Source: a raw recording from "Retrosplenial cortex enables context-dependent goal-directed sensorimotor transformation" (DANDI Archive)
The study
Thirsty head-fixed mice learn to lick for water within 1 s of a 3 ms single-whisker deflection, but only during one of two background noises, alternating every 20 trials. Licking after a 10 ms tone is always rewarded. The authors ask how context changes cortical activity from sensation to movement.

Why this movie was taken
One of many recordings across contexts, mice, laser sessions and calcium-insensitive controls; not chosen for what it shows. Awake mouse PB185 (female, P102), left dorsal cortex through the cleared skull; jRGECO1a (line inferred), brighter means more neuronal population calcium; no single cells resolved. One dF/F panel: anterior right, lateral up, midline at bottom; the top right corner is outside the brain and can flicker. Pink noise (whisker unrewarded): whisker deflection 2.9 s, tone 14.0 s, no-stimulus trial 25.3 s; no lick response recorded in any; other movements unlisted; no laser listed. 200 frames, 0-29.85 s, 0.15 s apart (15 raw frames averaged), lightly smoothed, enlarged 2x; pixels 27.8 µm. Each pixel's 25th percentile is subtracted; grey scale -3.0 to +8.7%. No haemodynamic, motion or bleaching correction, so blood volume and movement also alter brightness.

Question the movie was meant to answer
Does brightness change across dorsal cortex around each trial event or at other times, and if so where, when and for how long?

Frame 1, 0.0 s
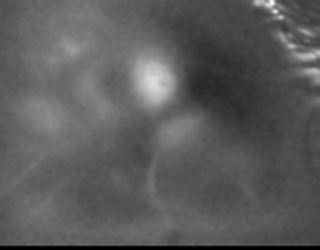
Neuronal populations across the left dorsal cortex are already unevenly active, 2.9 s before the first whisker deflection. The strongest calcium signal forms one compact focus in lateral mid-cortex, probably somatosensory. It lies about 1.2 mm anterolateral to the mapped whisker S1 site, toward tongue/jaw S1, so it may be a snout or lip representation rather than the cortex of the deflected whisker. A weaker patch lies just anteromedial to it, perhaps in forelimb or motor-related cortex, with diffuse patches further back. Cortex anterolateral to the focus sits at or below its own low baseline. With no trial event yet, this pattern could reflect spontaneous activity or self-generated movement such as whisking, though one frame cannot show whether it is rising or decaying. Thin lines are probably surface vessels, so blood volume may add to the signal.

jRGECO1a brightens when spikes let calcium into neurons, pooling many cells and their processes per pixel. In other work, whisker input travels through brainstem and thalamus to barrel cortex, then within tens of milliseconds to secondary somatosensory and whisker motor cortex. Licking recruits frontal motor areas and is often accompanied by widespread activity. Here pink noise makes the whisker unrewarded, and no lick response is recorded even to the rewarded tone. The recording can therefore probe sensory responses without a lick response, against this shifting internal background.

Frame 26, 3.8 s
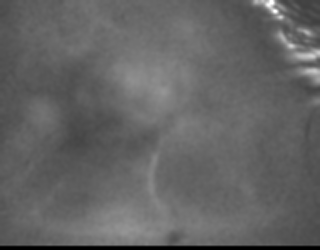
Cortical populations pass through rapid, changing activity patterns that mostly precede the whisker deflection, so most of this is ongoing activity. The initial focus is gone by 0.6 s, as the low anterolateral to it, deepest at 0.2-0.3 s, spreads over its site; by 1.2 s that has lifted and a separate low occupies posterior cortex. At 1.8 s a curved band lights up across lateral mid-cortex and then becomes a strong burst, reaching about 7% near mapped tongue/jaw S1 at 2.0 s. It collapses by 2.3 s, and a weaker focus returns nearby at 2.6 s.

These turnovers suit local bursts and lulls of synchronized firing, as known from quiet wakefulness, though unlisted movements could contribute.

At 3.0 s, the first view wholly after the deflection, a compact focus appears about 0.3 mm from mapped whisker S1, rising from about 1.4 to 3.4% with a weaker extension toward S2, and is mostly gone by 3.2 s. Place and latency suit a brief whisker response, though one trial cannot exclude coincidence. A stronger focus at 3.5 s, about 0.7 mm from that site, broadens into a modest patch by 3.8 s; starting some 0.4 s after the deflection, it may be spontaneous. Posteromedial cortex, probably retrosplenial, brightens from 1.8 s but dips at 2.7 and 3.5 s, faster than blood volume typically changes, favouring neuronal activity.

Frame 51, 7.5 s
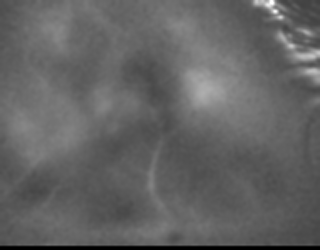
Cortical populations keep alternating between local bursts and lulls with no trial event in this interval, so most of this activity is probably internally generated or movement-related. A medial-central lull at 4.2 s gives way by 4.4 s to activity anterior to the 3.8 s patch, near mapped tongue/jaw S1, with a lull behind it. The site behind then ignites at 4.8 s, and by 5.0 s the anterior site has fallen into a lull.

Most of lateral cortex stays low or quiet until 5.7 s. Two neighbouring foci ignite at 5.9 s and grow to about 5.5%, more strongly than anything since the whisker deflection; the posterior one peaks at 6.0 s and the anterior one at 6.3 s, and both fade by 6.6 s. The same territory re-ignites as a ring around a dimmer centre at 6.9 s, fills in at 7.1 s and collapses by 7.4 s. At 7.5 s the anterior focus flares again beside a lull, and posterolateral cortex has risen. The focus is therefore repeatedly recruited rather than sustained.

This could be successive local recruitment and silencing, but the sampling cannot prove a travelling wave. Posteromedial cortex, probably retrosplenial, dims at 4.5 s and recovers by 4.8 s, again faster than blood volume typically changes.

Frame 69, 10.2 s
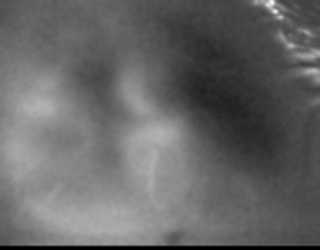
Cortex swings from local bursts into its deepest, widest lull so far, again with no trial event, so this is probably internally generated or movement-related. Scattered foci and the posteromedial strip active at 8.0 s have largely faded by 8.4 s. Two adjoining foci, probably somatosensory, then ignite at 8.7-8.9 s. A medial lull opens at 9.0 s, is interrupted at 9.2 s by a large, round lateral-central burst, and returns deeper at 9.3 s in anterior and medial cortex, probably including motor areas. By 9.6 s the low covers anterolateral cortex and reaches the bottom of the grey scale. Posterior cortex, probably visual, brightens from 9.2 s, and opposite changes in different regions argue against a uniform brightness artefact.

Probably many neurons paused firing together, resumed and paused again, as in synchronized lulls known from quiet wakefulness; blood volume may contribute, but rarely changes this fast. The lull contracts to central cortex by 9.8 s. By 10.2 s a central band and posteromedial cortex, probably retrosplenial, are active, leaving an anterolateral low. Posterior activity outlasts most earlier bursts, staying raised for about 1 s, but breaks into an arc around a dimmer centre, resembling the 6.9 s ring.

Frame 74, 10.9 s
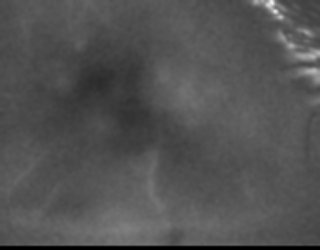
Central cortex, probably somatosensory, flips from burst to lull. The band active at 10.2 s is gone by 10.4 s, and its lateral part becomes one of the deepest lows so far, joining the anterolateral low. No trial event falls here, so a synchronized pause in firing, internally generated or movement-linked, is probable. The drop within about 0.15 s is fast even for jRGECO1a, whose signal in mouse visual cortex halves in about 0.4 s after a stimulus (PMC4846379). Movement might add to it, although tissue outside the brain stays still.

Anterior cortex recovers first, leaving by 10.5 s an arch-shaped lull around a slightly brighter spot, which suggests adjacent populations silence and recover separately. That lull holds through 10.7 s and grows shallower by 10.8 s, while a modest patch appears just anterior to it at 10.9 s.

Posterior activity, its dimmer centre largely refilled, fades mainly after 10.5 s, extending that episode to about 1.4 s. Only weak posteromedial signal, probably retrosplenial, remains as cortex settles into a quieter state.

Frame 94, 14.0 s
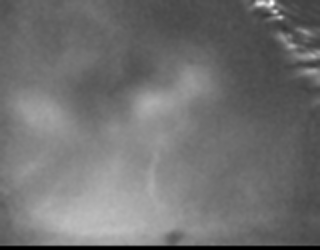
Cortex does not stay in the quieter state I suggested at 10.9 s: within about 0.5 s, the modest patch there grows into a broad burst across anterior cortex, probably tongue/jaw somatosensory and neighbouring motor areas, while posteromedial cortex, probably retrosplenial, falls into a lull. By 12.0 s that lull has lifted and activity centres on a compact lateral site, probably somatosensory, with a slightly dimmer core.

That site then produces the strongest burst so far, reaching the top of the grey scale at 12.3 s. It weakens by 12.5 s as anterior cortex drops into a broad lull, joins an elongated patch at 12.9 s, is itself a rounded lull by 13.4 s and is intense and compact again at 13.5 s. This suggests a locally excitable population that is repeatedly recruited and silenced. A small posterolateral patch, near mapped auditory cortex, flickers at 12.9-13.4 s, and separate posterior and anteromedial patches are active at 13.5 s.

By 14.0 s the lateral activity has split into two weaker foci, while posteromedial cortex has brightened broadly. This could include an arousal- or movement-linked rise, or blood volume. Because that rise began by 13.7 s and the lateral and posterior activity was already present, it cannot be assigned to the tone.

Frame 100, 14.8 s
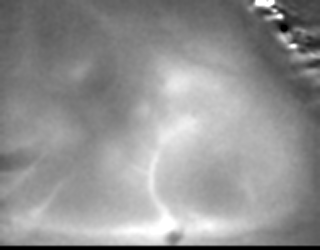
Cortex now shows its clearest event-timed response: 0.1-0.25 s after the tone, a compact, curved focus ignites at the mapped auditory site, where no focus stood at tone onset, though a fainter patch had flickered there up to 13.4 s. Its place and timing suit auditory cortex driven through the thalamus, though one trial cannot exclude coincidence. The focus stays strong at 14.3 s and is mostly gone by 14.6 s, while cortex medial and anterior to it, around whisker S1, dips, perhaps through inhibition or another spontaneous lull.

A second, broader phase begins around 14.4 s. Anterior, central and midline cortex, probably somatosensory, motor and retrosplenial areas, brighten together and are still elevated at 14.8 s, while a frontal-medial patch, near whisker motor cortex, lags. Within cortex away from the midline the rise is strongest, about 8%, at a medial-central site, probably hindlimb somatosensory cortex, at 14.6 s. Tissue outside the brain shifts abruptly from 14.3 s, so the mouse probably moved, although no lick response is recorded; arousal may add to this. Vessels sharpen and gain dark edges, so brain motion or blood volume probably contributes to this phase.

The posteromedial rise at 14.0 s had lost about half its size by 14.3 s, before the broad phase lifted that region again.

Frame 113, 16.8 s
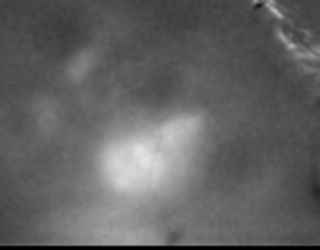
The widespread phase after the tone narrows to a strong, local burst at the medial-central site that already peaked at 14.6 s, probably hindlimb somatosensory and neighbouring motor cortex. Anterior cortex stays raised through 15.5 s, so the broad phase lasts at least 1.1 s, then largely collapses by 15.9 s. Until then rapid local bursts and lulls nearly stop, which suits an aroused or moving state: in barrel cortex, slow membrane potential swings shrink during whisking compared with quiet (PMC10263341). The midline brightens further at 15.2-15.5 s in continuity with a sharply outlined curved vessel; both then fade together, so blood volume or brain motion likely contributes heavily there, beside any retrosplenial activity.

The medial-central site only eases to about 6% at 15.2-15.5 s, then strengthens again by 15.8 s and reaches the top of the grey scale around 16.2 s as activity extends anterolaterally. It is weaker but present at 16.8 s. Raised since about 14.4 s, it belongs to the response that follows the tone rather than starting nearly 2 s later. Its position suits hindlimb cortex with recruitment toward forelimb cortex, so limb or postural movement is plausible; tissue outside the brain shifts again at 15.6-16.2 s. Surrounding cortex meanwhile dims, leaving weak posterior patches, which argues against uniform brightening.

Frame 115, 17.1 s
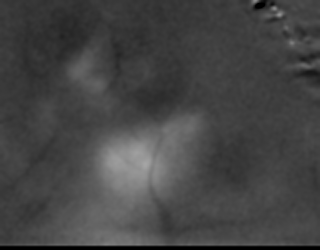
The medial-central population, probably limb somatosensory and neighbouring motor cortex, is winding down where it ignited, with no sign of its activity moving on. Its signal drops stepwise over 0.3 s, from about 7 to 4%, but is still clear at 17.1 s, more than 2.5 s after it first rose. The anterolateral arm, perhaps forelimb cortex, fades from about 4 to 1% while the posteromedial core stays brighter. About half of the core's fall is shared by the whole cortex, which dims by some 1.6%, so reduced firing plus jRGECO1a's own decay probably explains only part of it.

Vessels also darken, notably the curved one running through the focus toward the midline. A delayed rise in blood volume after the preceding activity would absorb more light and do this. Brain motion could too, since tissue outside the brain shifts sharply at 17.0 s, so not all the dimming reflects quieter neurons.

Meanwhile a weak posterolateral patch spreads anteromedially by 17.1 s, perhaps the start of another local recruitment.

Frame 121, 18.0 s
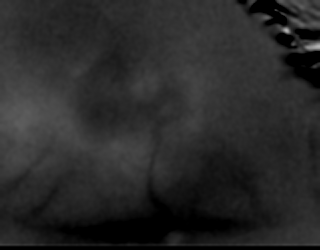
The medial-central population, probably limb somatosensory and neighbouring motor cortex, completes its decline, interrupted by one small rebound. Its core recovers from about 4 to 5.4% by 17.4 s, and the anterolateral arm briefly with it at 17.2 s; part of this is shared by the whole cortex, so only a little renewed firing, perhaps from continued limb or postural movement, is needed. The core then fades to a faint remnant by 17.9 s, ending an episode of roughly 3.4 s, the longest local activity so far. The posterolateral patch narrows to a streak and fades too, so it did not start a wider recruitment.

From 17.6 s, much of cortex dims and a midline strip, joined by the curved vessel, drops to the bottom of the grey scale. This vascular pattern suits blood filling the veins and sagittal sinus after sustained activity, or brain motion, more than silenced retrosplenial neurons. A rounded lateral-central lull forms while posterior cortex, probably visual, brightens modestly, so some regional neuronal change probably persists beneath it.

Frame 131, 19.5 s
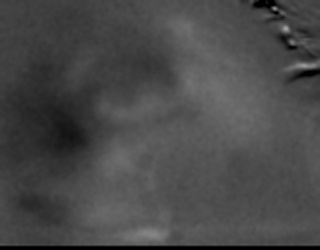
Posterior cortex, probably visual, goes from burst to lull with no trial event, so this is probably internally generated or movement-related. Its modest 18.0 s activity fades by 18.5 s, then a broad burst ignites by 18.8 s, tightens to a compact focus at 19.1 s and gives way to a deep lull by 19.5 s. A dip appears on the focus's anteromedial side at 19.2 s, so silencing probably begins at its edge. A posteromedial patch flares at 19.2 s and also becomes a low.

Lateral-central cortex, probably somatosensory, flickers separately: a small focus appears at 18.3 s, vanishes, and returns in varying form from 18.6 to 19.2 s. A broad anterolateral band then brightens as posterior cortex falls silent.

The dark vessels fade by 18.5 s, consistent with blood volume or brain position recovering, but the bright vessel outline seen before the tone does not return, so part of that shift outlasts the episode. The remaining posterior midline low is rounded, not vessel-shaped, and lifts within about 0.15 s after 19.1 s; I probably underweighted a retrosplenial pause at 18.0 s, though motion remains possible.

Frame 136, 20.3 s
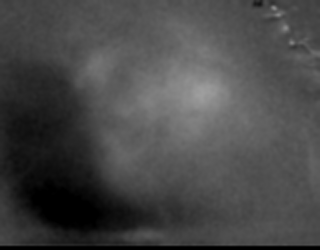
Cortex splits into an active anterior half and a silenced posterior half with no trial event, so this is probably internally generated or movement-related. The 19.5 s posterior lull shrinks and lifts by 20.0 s, so what follows is a separate pause. It starts in posteromedial cortex, probably retrosplenial, at 20.1 s, and by 20.3 s has engulfed posterior cortex, probably visual, which was still mildly active. The low reaches the bottom of the grey scale posteromedially and follows no vessel. Synchronized loss of firing fits best, perhaps spreading, but so steep a fall within 0.15 s, faster than jRGECO1a usually decays, leaves room for movement.

Meanwhile lateral-central cortex, probably somatosensory, develops from a small spot at 19.6 s into an arc. A neighbouring anterior population flips from a low at 19.8 s to a focus at 20.0 s, peaks at 20.1 s and remains active, more weakly. These opposite changes argue against uniform dimming.

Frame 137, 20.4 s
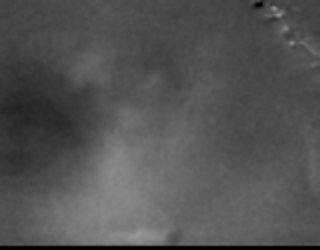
Posteromedial cortex, probably retrosplenial, ends its pause abruptly: within 0.15 s it swings from the bottom of the grey scale to a broad, moderately active patch reaching into medial-central cortex. Having first dimmed at 20.1 s, it was low for only about 0.3 s. Many neurons resuming firing together fits best, as when a lull ends in quiet wakefulness, because jRGECO1a rises quickly with calcium and blood volume rarely changes this fast. No trial event falls here.

Posterior cortex, probably visual, which dimmed later, stays low but less deeply, with the remaining lull centred posterolaterally. The region that paused first has thus recovered first, which suits a pause passing across cortex, though two frames cannot separate that from independent local timing.

Meanwhile the anterior focus almost vanishes and the lateral-central arc breaks into faint remnants, so the anterior-posterior split has dissolved. That loss is again fast for the indicator, so movement may contribute, but the opposite changes still argue against a uniform artefact.

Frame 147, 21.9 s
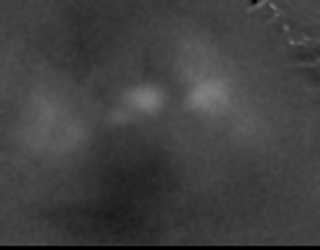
Posterior cortex, probably visual, sinks into its deepest lull yet while lateral-central cortex, probably somatosensory, begins a sustained burst. With no trial event here, both are probably internally generated or movement-related. The easing at 20.4 s was not a recovery: at 20.6 s much of posterior cortex reaches the bottom of the grey scale, at 20.7 s the low is shallower but extends anteriorly, and at 20.9-21.0 s it bottoms out again. It has largely lifted by 21.2 s. Stepwise deepening and easing, each within about 0.15 s, suits populations pausing and partly resuming together; tissue outside the brain stays nearly still, which weakens movement as the cause.

The lateral-central population grows from a small spot at 20.7 s, beside the silent zone, to a bright focus by 21.0 s. Its strongest activity then shifts slightly posteromedially, while an adjoining anterior site, near mapped tongue/jaw S1, stays in place. By 21.9 s these are two separate foci, about 1.2 s after onset, suggesting neighbouring populations sustained partly independently.

Posterior cortex shows smaller, brief edge lows at 21.5 and 21.8 s, then weak activity, as medial-central and posteromedial cortex dim.

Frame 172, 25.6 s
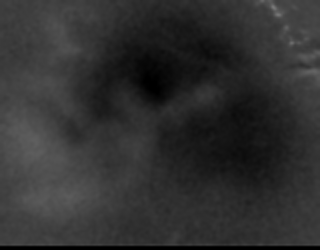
Posterior cortex, probably visual, cycles between bursts and lulls, while anterior cortex falls into the deepest, widest lull so far, starting before the no-stimulus trial at 25.3 s. This is therefore probably internally generated or movement-related.

Posterior cortex brightens from 22.1 s and is strongly active through 22.8 s, joined by anterior cortex at 22.5 s and a compact lateral focus at 22.7 s. The former lateral-central site, probably somatosensory, becomes a low by 23.1 s, while posteromedial cortex, probably retrosplenial, is still active. By 23.7 s posteromedial and posterior cortex are silent, and lateral-central activity returns in patches.

Posterior activity rebuilds from 24.5 s and by 25.1 s borders a vast anterior and medial low, which argues against uniform dimming. At 25.2 s a lateral-central focus flares beside that low. At 25.5 s the silence engulfs posterior cortex too, leaving nearly half of dorsal cortex at least 2% below baseline. It lifts within about 0.15 s: by 25.6 s posterior and medial cortex have partly recovered, and two lows remain, anterior and lateral-central, split by a weakly active strip, suggesting that neighbouring populations resume firing separately. Blood volume or motion may deepen these lows. In other work, ongoing activity explains much of the trial-by-trial variability of widefield responses (PMC6510533), so single-trial responses, including the tone's, need caution.

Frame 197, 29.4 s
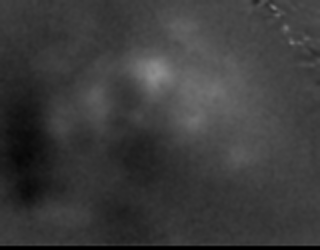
Cortical regions flip between activity and silence in the 4 s after the no-stimulus trial, so these swings are probably internally generated or movement-related. The anterolateral lull does not simply persist: it nearly lifts at 26.0 s and returns to the bottom of the grey scale at 26.1 s. At 26.3 s posteromedial cortex, probably retrosplenial, is strongly active, but by 26.6 s it is itself a lull. By 26.9 s anterior and lateral-central cortex burst while posterior cortex goes low, and at 27.2 s posterior and posteromedial cortex bottom out beside a bright focus near mapped tongue/jaw S1. Posterior and posteromedial cortex are active again at 28.1-28.2 s, with an anterior low.

A lateral-central population, probably somatosensory, is low at 25.6 s, bursts at 26.9 s and again nearby at 27.3 s, is low at 27.6 s within an active surround, and flares at 27.8 s. After a quieter state at 28.8 s it re-ignites at 29.0 s, peaks at 29.1 s and is still compactly bright at 29.4 s as posterior cortex goes low. This supports a locally excitable population that is repeatedly recruited and silenced.

The opposite regional changes argue against uniform blood-volume dimming. Many flips occur between successive views, too fast for this sampling to show a travelling wave or a true rhythm. Because these unprompted bursts rival or exceed anything seen soon after the whisker deflection, the tone response rests on its latency and location, not its size.

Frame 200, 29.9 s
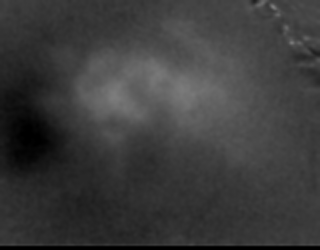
Lateral-central cortex, probably somatosensory, passes from one intense focus to broader shared activity, while posterior cortex, probably visual, pauses repeatedly. With no trial event here, both are probably internally generated or movement-related. The compact focus weakens by 29.6 s, when it and neighbouring sites form a loose ring around a dimmer centre. That centre partly fills by 29.7 s, and by 29.9 s the posterior side has strengthened, which suggests that adjoining populations are recruited as the first one quietens.

The posterior lull largely lifts at 29.6 s as a separate posteromedial low, perhaps retrosplenial, appears for about one frame. Posterior signal then falls to the bottom of the grey scale by 29.7 s, and the low's deepest part lies more medially by 29.9 s. Such abrupt reversals suit synchronized pauses, though movement may contribute.

Because lateral-central activity persists through this posterior recovery and relapse, the anterior and posterior regions are only loosely opposed.

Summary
Dorsal cortex works here as a mosaic of neuronal populations that fire and fall silent together, locally and briefly; jRGECO1a reports their pooled calcium. In pink noise and without a recorded lick response, lateral-central cortex, probably somatosensory between the mapped whisker and tongue/jaw sites, was repeatedly recruited (0.0, 9.2, 12.3, 13.5, 21.0 and 29.1 s; strongest at 12.3 s) and silenced (10.4-10.8 and 13.4 s). Posterior cortex, probably visual, and posteromedial cortex, probably retrosplenial, also swung between bursts and pauses. The widest lull, at 25.5 s, covered nearly half of dorsal cortex but began before the no-stimulus trial. Most swings lacked a trial event, so they were probably internally generated or movement-related. Focal frame-to-frame changes were about five times larger here than in the calcium-insensitive control, which favours neuronal calcium.

The tone gave the clearest event-timed response: a compact focus at the mapped auditory site, then from 14.4 s a broad anterior, central and midline rise. Medial-central cortex, probably hindlimb somatosensory and motor, stayed active from about 14.4 to 17.9 s. Tissue outside the brain shifted from 14.3 s, so movement probably accompanied this phase. Vessels, bright before the tone, were dark at 17.1-18.2 s and barely visible later. Mean brightness also stayed about 1% lower after 20 s than before the tone, so blood volume or brain position shifted lastingly, and lull depths before and after are not strictly comparable.

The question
Partly answered. Brightness changes continually across dorsal cortex, mostly outside trial events, in local episodes lasting from about 0.15 to 3.4 s.

- Whisker (2.9 s): a compact focus about 0.3 mm from mapped whisker S1 appears at 3.0 s, rises to about 3.4% and is mostly gone by 3.2 s. It is a candidate response, but similarly sharp spots arise nearby without a stimulus, and whisker deflections in other recordings gave mixed results.
- Tone (14.0 s): auditory cortex responds within 0.1-0.25 s, remains strong at 14.3 s and is mostly gone by 14.6 s. The same site sharpened after one other tone in this mouse and one in a second mouse, but not in the calcium-insensitive control. The broader rise lasts from 14.4 s to at least 15.5 s, probably with movement or arousal.
- No stimulus (25.3 s): swings precede and follow it, with no distinct response.

With one trial of each type, no movement record and no haemodynamic correction, the tone response is probable and the whisker response only possible. Context effects cannot be judged.

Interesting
1. Active populations around a dimmer centre. Loose rings appear at 6.9 and 29.6-29.9 s, and an arch-shaped lull at 10.5-10.7 s. Neighbouring populations may be recruited or inhibited at different times, perhaps one body-part representation against its surround. Low to moderate confidence. Map whisker, snout, limb and visual areas in this mouse, then image faster with interneuron labelling.

2. Abrupt regional pauses. Posterior cortex reaches the bottom of the grey scale at 20.6, 20.9 and 29.7 s, and anterior cortex at 9.6 and 25.4-26.1 s, often between opposite states in successive views. Local bursts and lulls nearly stop at 14.7-15.5 s, as expected if they belong to quiet wakefulness. Moderate to high confidence in regional pauses, low in mechanism. Combine faster imaging, silicon-probe recording and pupil and face video.

3. A long medial-central episode, then dark vessels. Activity at 14.4-17.9 s, with the midline darkening from 17.6 s, could reflect limb or postural movement after the tone followed by increased blood volume. Moderate confidence for a neuronal component, low for its cause. Test with limb tracking and simultaneous reflectance imaging over many tones.

